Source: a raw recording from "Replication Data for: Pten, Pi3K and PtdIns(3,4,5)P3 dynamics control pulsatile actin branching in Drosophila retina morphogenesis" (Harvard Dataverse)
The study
The authors film living Drosophila retinas (pupal, inferred; exact age not recorded) by confocal microscopy. They compare wild-type eyes with eyes altered for Pten, Pi3K or Rac, using reporters of junctions, F-actin, myosin II, Abi, PIP3, Rac1, Pi3K and Pten. Pi3K makes the lipid PIP3 and Pten removes it.

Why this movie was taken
It is one of several wild-type recordings to set beside the mutant eyes. Grey is alpha-Catenin::Venus, marking adherens junctions. Single panel, face-on view: each ommatidium has four cone cells inside two primary pigment cells, surrounded by lattice cells and bristles. There are 60 frames, 60 s apart, 0 to 59 min; time 0 is the first frame shown. No stimulus is recorded. Scale: 0.130 µm per pixel in the record; the view is downscaled, so whether this applies to the displayed pixels is unsure. Each frame is a smoothed z projection, aligned and drift-corrected; black margins are padding. The eye is curved and the slab thin, so dark edges, a changing visible area or fading can reflect focus drift or bleaching, and whole-field jumps are probably movement.

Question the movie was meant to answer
Do cell contacts and cell shapes in the wild-type retina change over about an hour, and if so, where and how?

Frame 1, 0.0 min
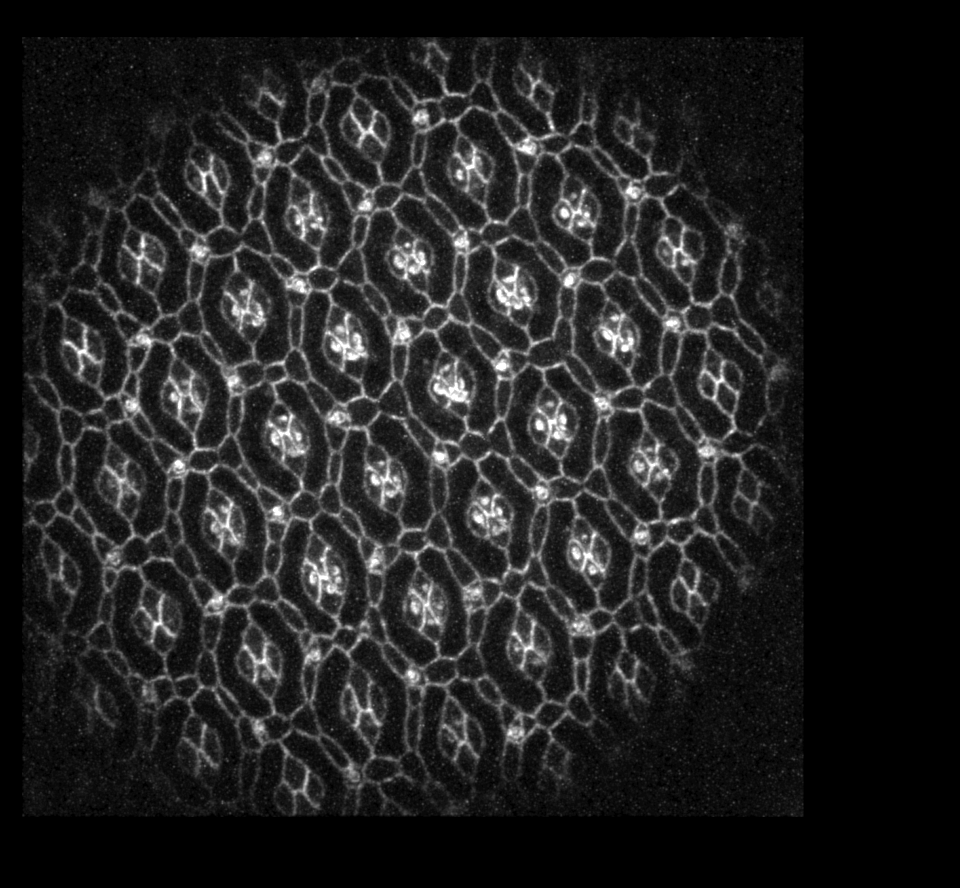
The wild-type retina is an epithelium of repeating ommatidia whose cells hold each other through adherens junctions, where alpha-Catenin links the cadherin complex to the actin cytoskeleton. Here alpha-Catenin::Venus outlines four cone cells at each ommatidial centre, two large primary pigment cells wrapped around them, and a shared lattice between neighbours. Lattice cells form mostly a single row: narrow secondary cells along the sides, compact tertiary cells at some corners, and small, intensely labelled bristle groups at others. Sorting is therefore complete, but pruning is not. One side carries two small cells end to end where a finished lattice has one secondary cell, extra small cells sit wedged against some bristle groups, and at least one tertiary cell touches only two primary cells instead of three. In other work, rearrangement and cell death pare the single row down to this final pattern by about 30 hours after pupariation (PMC2895643), so the eye is probably near the end of that period.

In other work on this tissue, actomyosin contracts lattice contacts in pulses and protrusive branched actin expands them again; PIP3, made by Pi3K and removed by Pten, is a candidate regulator of that balance through Rac. This recording supplies the unperturbed baseline: do contacts shorten, lengthen or swap partners within an hour?

At the start, the junctional network is continuous, and cone cells meet along a strongly labelled central contact. Bright round bodies within the central cone groups could be vesicles or deeper photoreceptor junctions; their rarity toward the margin probably reflects the curved eye's sampling depth. One frame cannot reveal tension or pulsing.

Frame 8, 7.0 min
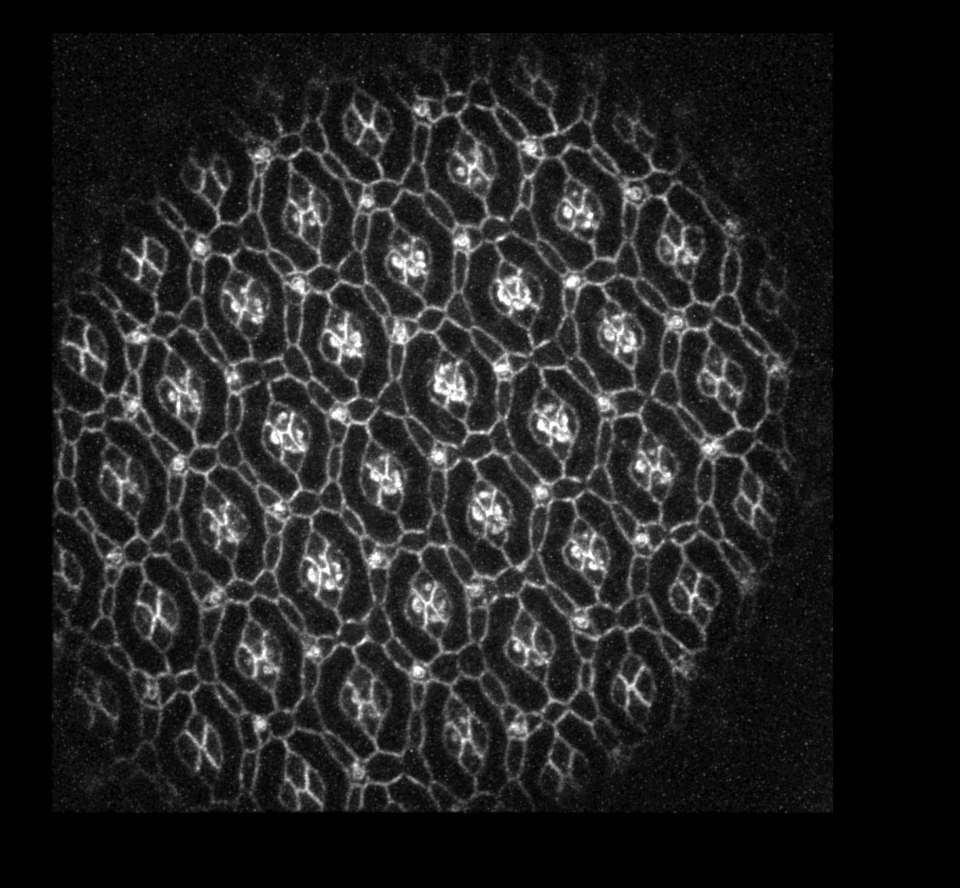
The lattice as a whole keeps its architecture over these seven minutes, while single corners are already remodelling. At one corner near the middle of the field, the short contact between two secondary cells shrinks by about a third as the adjoining tertiary cell pushes its tip toward it, the start of a neighbour exchange. At another corner, a tiny outlined profile closes to a bright spot within about two minutes, and the spot then spreads into the border between the lattice cells around it. This could be a surplus cell finishing its exit, or an overlap of folded junctions; its beginning was not filmed.

Elsewhere, lattice cell areas swing by about 12% over the interval, several times the scatter between single frames, without a common direction. Contraction and re-expansion of individual cells would produce this, but alpha-Catenin alone does not show those forces.

Cone and pigment cell junctions fade on one flank of the eye while cone contacts brighten on the opposite flank. This paired change fits a shift of the sampled slab across the curved epithelium better than junction loss and assembly.

The round bodies in central cone groups keep broadly similar arrangements, which makes rapidly trafficking vesicles less likely; deeper photoreceptor-associated structures remain a plausible guess.

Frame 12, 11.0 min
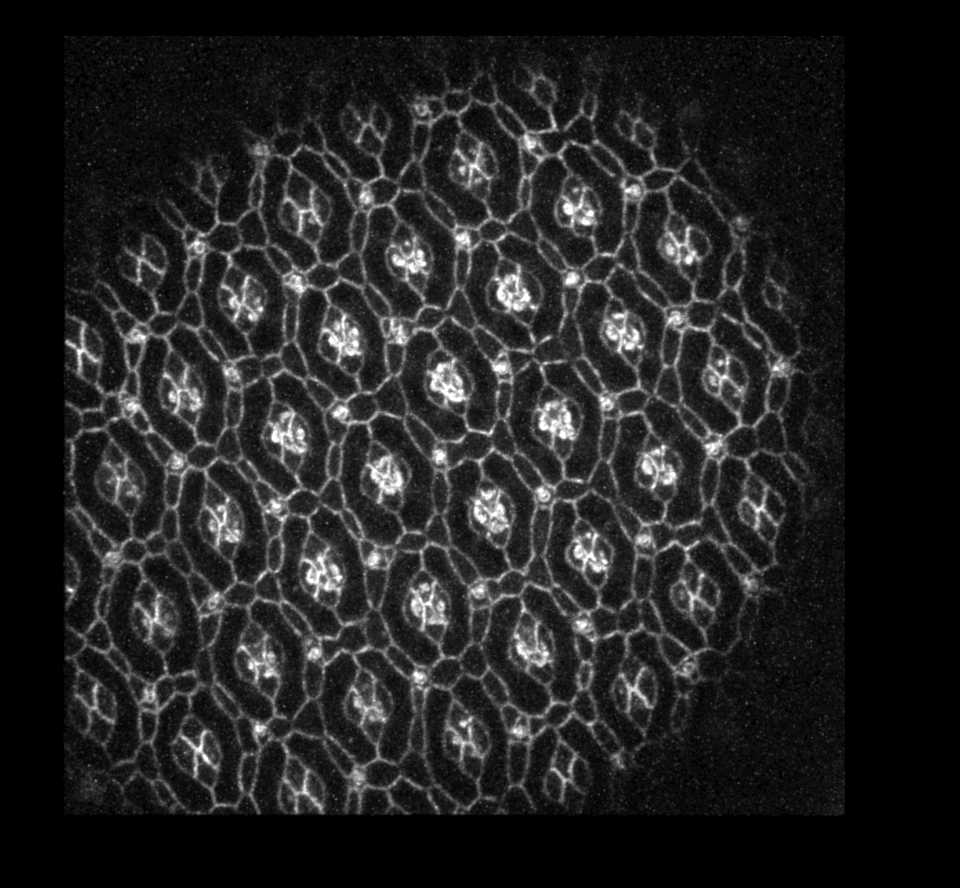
One lattice corner completes a neighbour exchange. The two secondary cells that met there lose their last contact at about 10 minutes, and the tertiary cell slides its tip between them and touches a third primary pigment cell. A tertiary cell is defined by three such contacts, so this step moves the corner toward its finished pattern; death elsewhere in the row and adhesion to primary cells are both thought to drive tertiary cells into their niches (PMC2895643). At a second corner, the bright spot has resolved into an ordinary border between lattice cells by about 9 minutes.

Most other neighbours stay together. Individual lattice cells change area by roughly 9% in these four minutes, more than measurement scatter, but expansion and contraction nearly cancel across the tissue.

In the cone groups, the round bodies thin out along one flank, leaving plain four-cell outlines, and the outer junctions there dim. On the opposite flank the bodies become more numerous and brighter within ommatidia that had shown mostly cone contacts. This graded, reciprocal change fits a tilt in sampling depth across the dome better than coordinated assembly and loss. It strengthens the view that the bodies lie below the cone junctions, perhaps in photoreceptor apices, though their identity remains a guess.

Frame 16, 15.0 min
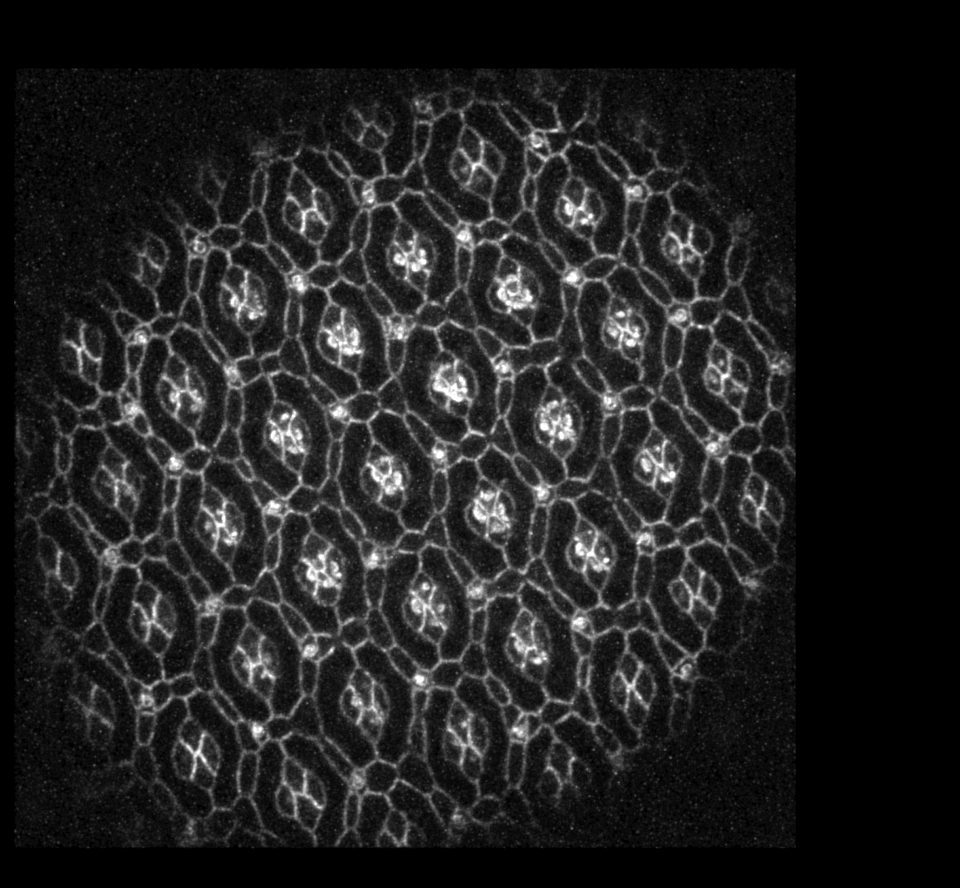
The corner exchange holds: the tertiary cell keeps its new contact with a third primary cell, and the two secondary cells it parted do not meet again. Alpha-Catenin is sparse along parts of the remodelled borders, as expected while a junction is being rebuilt. Beside one bristle group, a small cell that was clearly outlined narrows to a slit, either a surplus lattice cell leaving the surface or a bristle-lineage cell closing its apex. Other lattice cells mostly keep their partners and change area in both directions, so these remodelling events are local.

The cone groups look much the same until 14 min, then change within a minute. Round bodies lose about a fifth of their bright area across many ommatidia, leaving the four-cone junctions clearer, while junctions dim on one flank and hardly elsewhere. Cells would hardly dismantle structures in so many ommatidia at once, and the field jumps at the same step; a more apical, slightly tilted slab through the dome would explain both changes. This supports the bodies lying beneath the cone junctions, perhaps at photoreceptor apices. The ommatidia newly visible at one edge come from the field shift, not growth.

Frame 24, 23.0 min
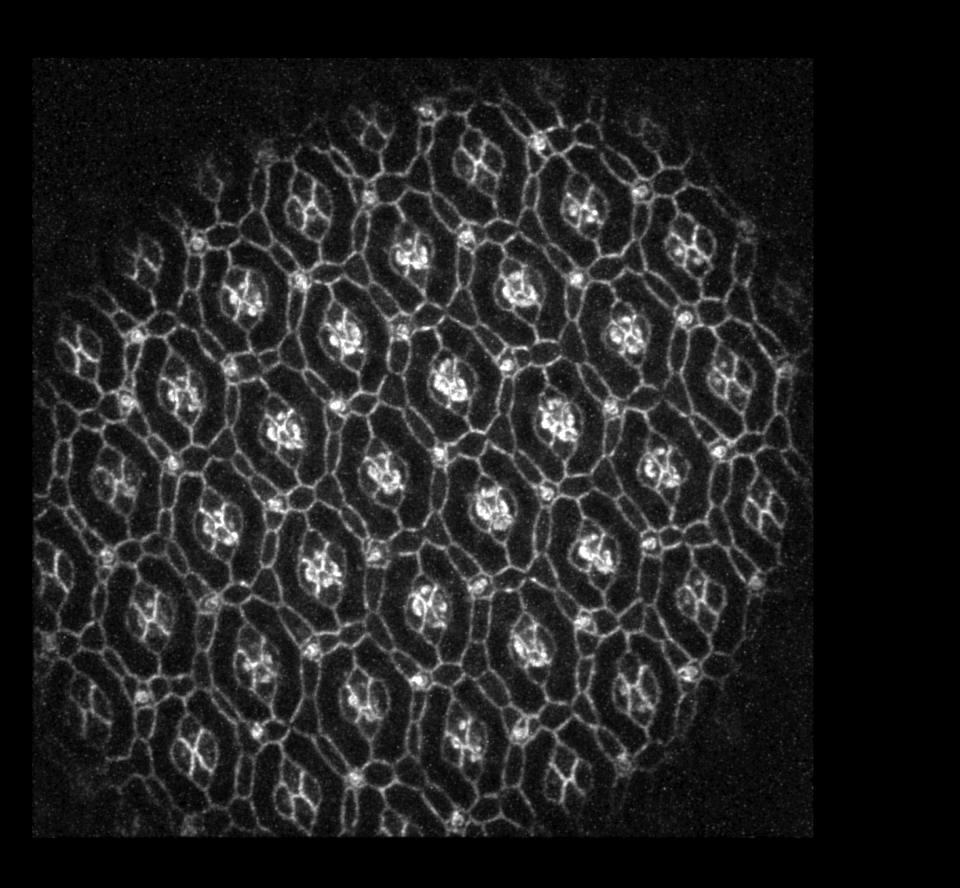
Pruning continues at the bristle corners while most of the lattice keeps its connectivity. The slit-like cell beside one bristle group is gone by about 18 minutes, and a second small cell, beside another bristle group, shrinks from a clear outline to a sliver by 22 to 23. Loss of single apices within ten minutes or so fits surplus cells leaving the epithelium, as expected in this period of programmed death, though no death marker is present and a bristle-lineage cell closing its apex would look similar. At the exchanged corner, the tertiary cell lengthens its contact with the third primary cell by about half, so the new junction is growing.

Elsewhere, lattice cells swing by about 14% in area without a shared direction, and alpha-Catenin cannot assign the forces.

The cone groups recover much of what they lost between 14 and 15 minutes, but gradually. Round bodies become brighter and more crowded inside many central groups, mostly from about 18 minutes. A slightly deeper slab through the dome would produce this, so recovery favours focus drift over assembly. The bodies remain confined to the cone centres, as photoreceptor apices would, though a modest real change in them cannot be excluded.

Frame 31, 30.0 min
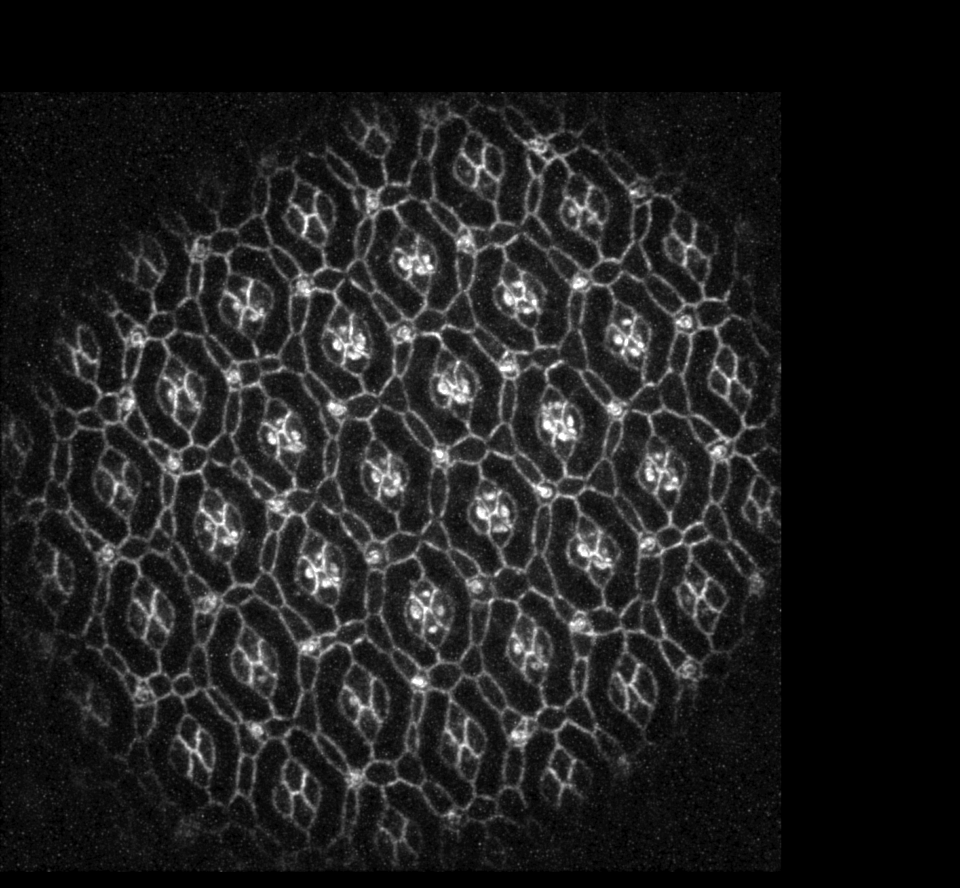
The wild-type lattice reaches the half hour with its overall pattern intact and a few corners tidier. The sliver-like cell beside one bristle group disappears by 28 to 30 minutes, and that group now shows a ring of junction around its bright core, as if its outer cell had closed round it. On the side that carries two cells end to end, the smaller cell loses about a quarter of its apical area from 24 to 30 minutes; it had swung as far before, so this is not yet clearly different from pulsing. The new tertiary contact keeps its length. Other cells widen, narrow and bow by about 12% in area, without a net trend.

From 23 to 29 minutes the cone groups keep their crowded bright bodies. At 30 minutes the bodies lose about a quarter of their bright area within a minute across many ommatidia, leaving separate rounded spots and clearer cone junctions, while junctions dim mainly on one flank and the field jumps. This repeats the 14-to-15-minute step, so a more apical, tilted slab, perhaps from refocusing, explains it better than a coordinated cellular response. That again places the bodies beneath the cone junctions, though not what they are.

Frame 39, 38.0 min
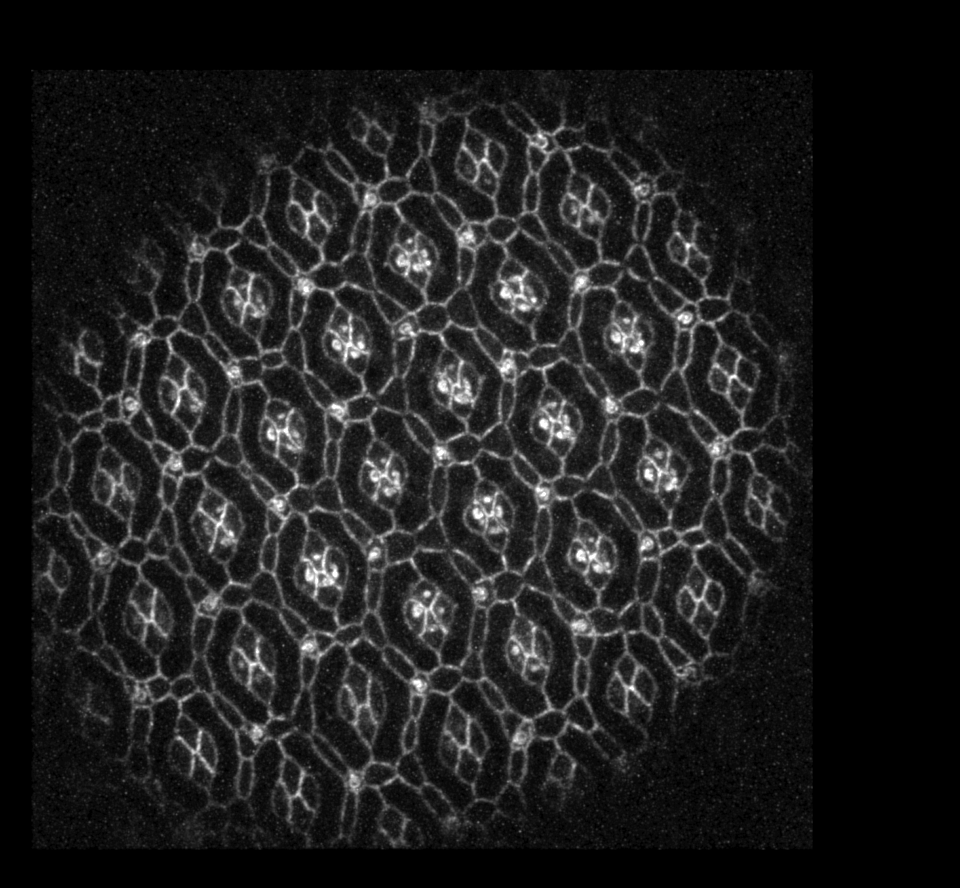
A lattice cell is now being squeezed out of the surface. On the side with two cells end to end, the smaller one shrinks steadily to less than half its apical area between 30 and 38 minutes, far beyond its earlier swings of about a fifth around the mean and beyond the 15% typical of other lattice cells. Its junctions stay closed around it as it narrows, so the epithelium is not breached. Surplus cells on such a side are normally removed by programmed death (PMC2895643), and that is the likeliest cause here, though nothing in the movie reports caspase activity and no death marker is present. Elsewhere, most neighbours hold, and areas rise and fall without net change.

In the central ommatidia, the round bodies lose a little more of their crowding, and individual bodies mostly hold their places among the cone contacts. That persistence suits anchored structures, such as photoreceptor-associated junctions, better than freely moving vesicles, though their identity remains a guess. Unlike after 15 minutes, they do not recrowd within eight minutes, so that earlier rise was probably not a regular cellular cycle. Cone outlines fade at one flank as more marginal cells enter view opposite, which fits drift across the dome better than junction turnover.

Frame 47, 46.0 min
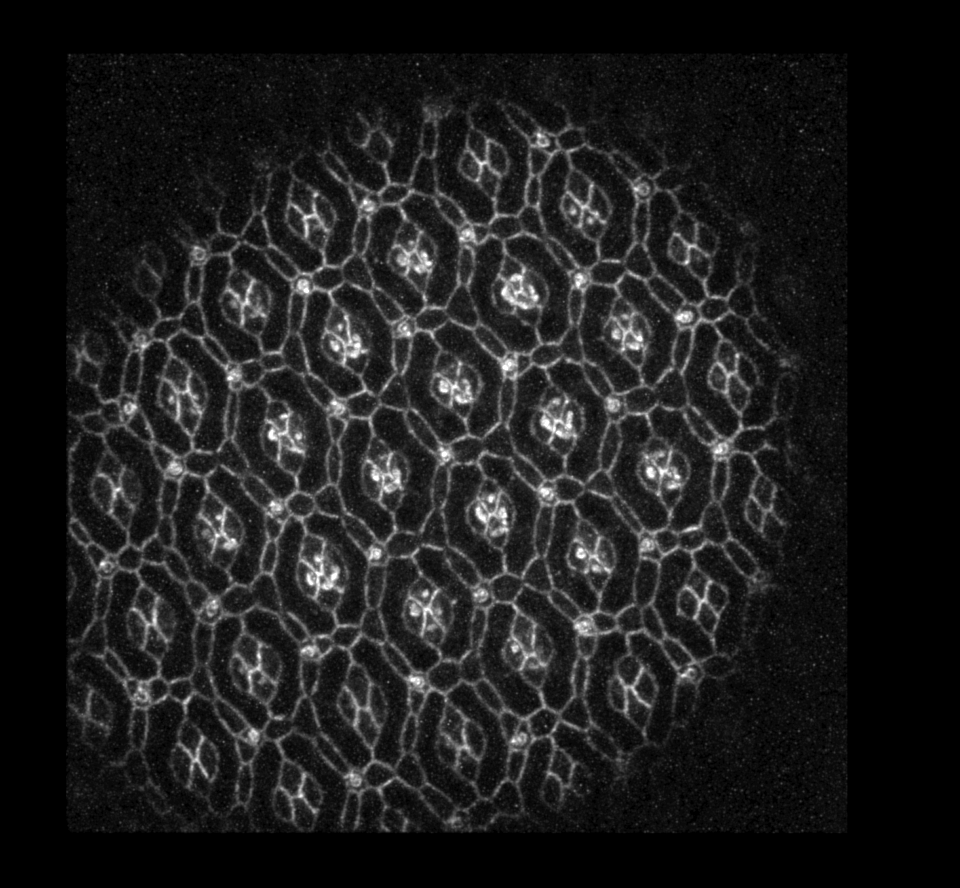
The shrinking lattice cell closes completely. Its apex dwindles to a point by about 42 to 43 minutes and no outline remains by 45 to 46, so about twenty minutes separate the start of its steady contraction from its loss. The secondary cell beside it lengthens into the vacated stretch as its junctions draw together toward the tertiary cell, leaving one cell where there had been two. Whether the dying cell constricted itself or its neighbours squeezed it cannot be read from junctions alone.

Reversible change continues elsewhere. One round lattice cell beside a bristle group loses about a quarter of its apical area from 40 to 44 minutes and starts to regain it by 46, staying round throughout. Its neighbours do not change with it, so this looks like a pulse of one cell rather than a pull through the tissue or a shift in focus.

Round bodies become more crowded in a few central cone groups, most clearly toward one flank, while others barely change. Because other cone groups do not follow, a tilt across the dome is the simpler reading, though local reorganization beneath the cone cells is possible.

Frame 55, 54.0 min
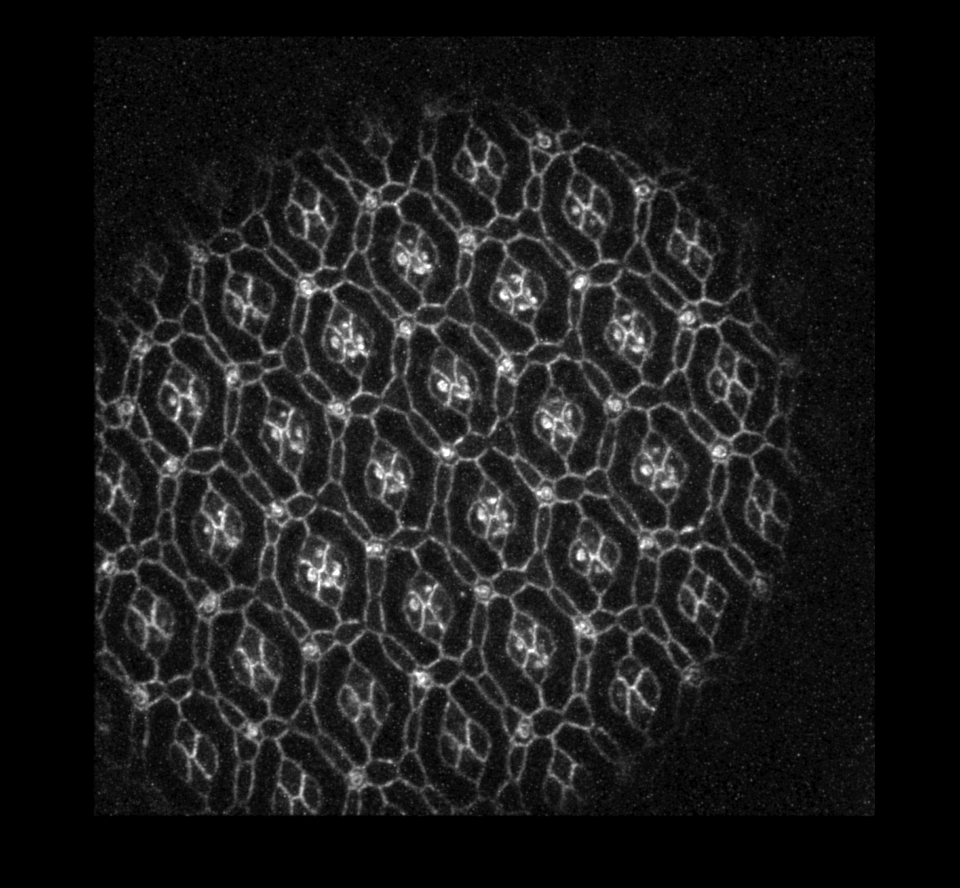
The lattice heals where a cell was lost. The neighbouring secondary cell now fills that whole side and, by about 48 to 50 minutes, shares a clearly outlined new contact with the tertiary cell. The side thus reaches the one-cell state of the finished lattice, with a real change of partners behind it.

Several small lattice cells, some of them beside bristle groups, become more elongated. One that was nearly circular at 46 minutes is oval by about 50 and half again as long as wide by 54, without losing area, so it is being stretched or is extending rather than constricting. Protrusive expansion along its contacts, as proposed for this tissue, would fit, but so would pulling by adjoining cells; alpha-Catenin cannot reveal the force. Averaged over all lattice cells, area does not change.

In the upper central ommatidia, the round bodies become less crowded by 54 minutes, while one group toward the opposite flank gains them. Cone junctions fade at the first flank's margin and sharpen on part of the other, so tilt across the dome remains likelier than turnover.

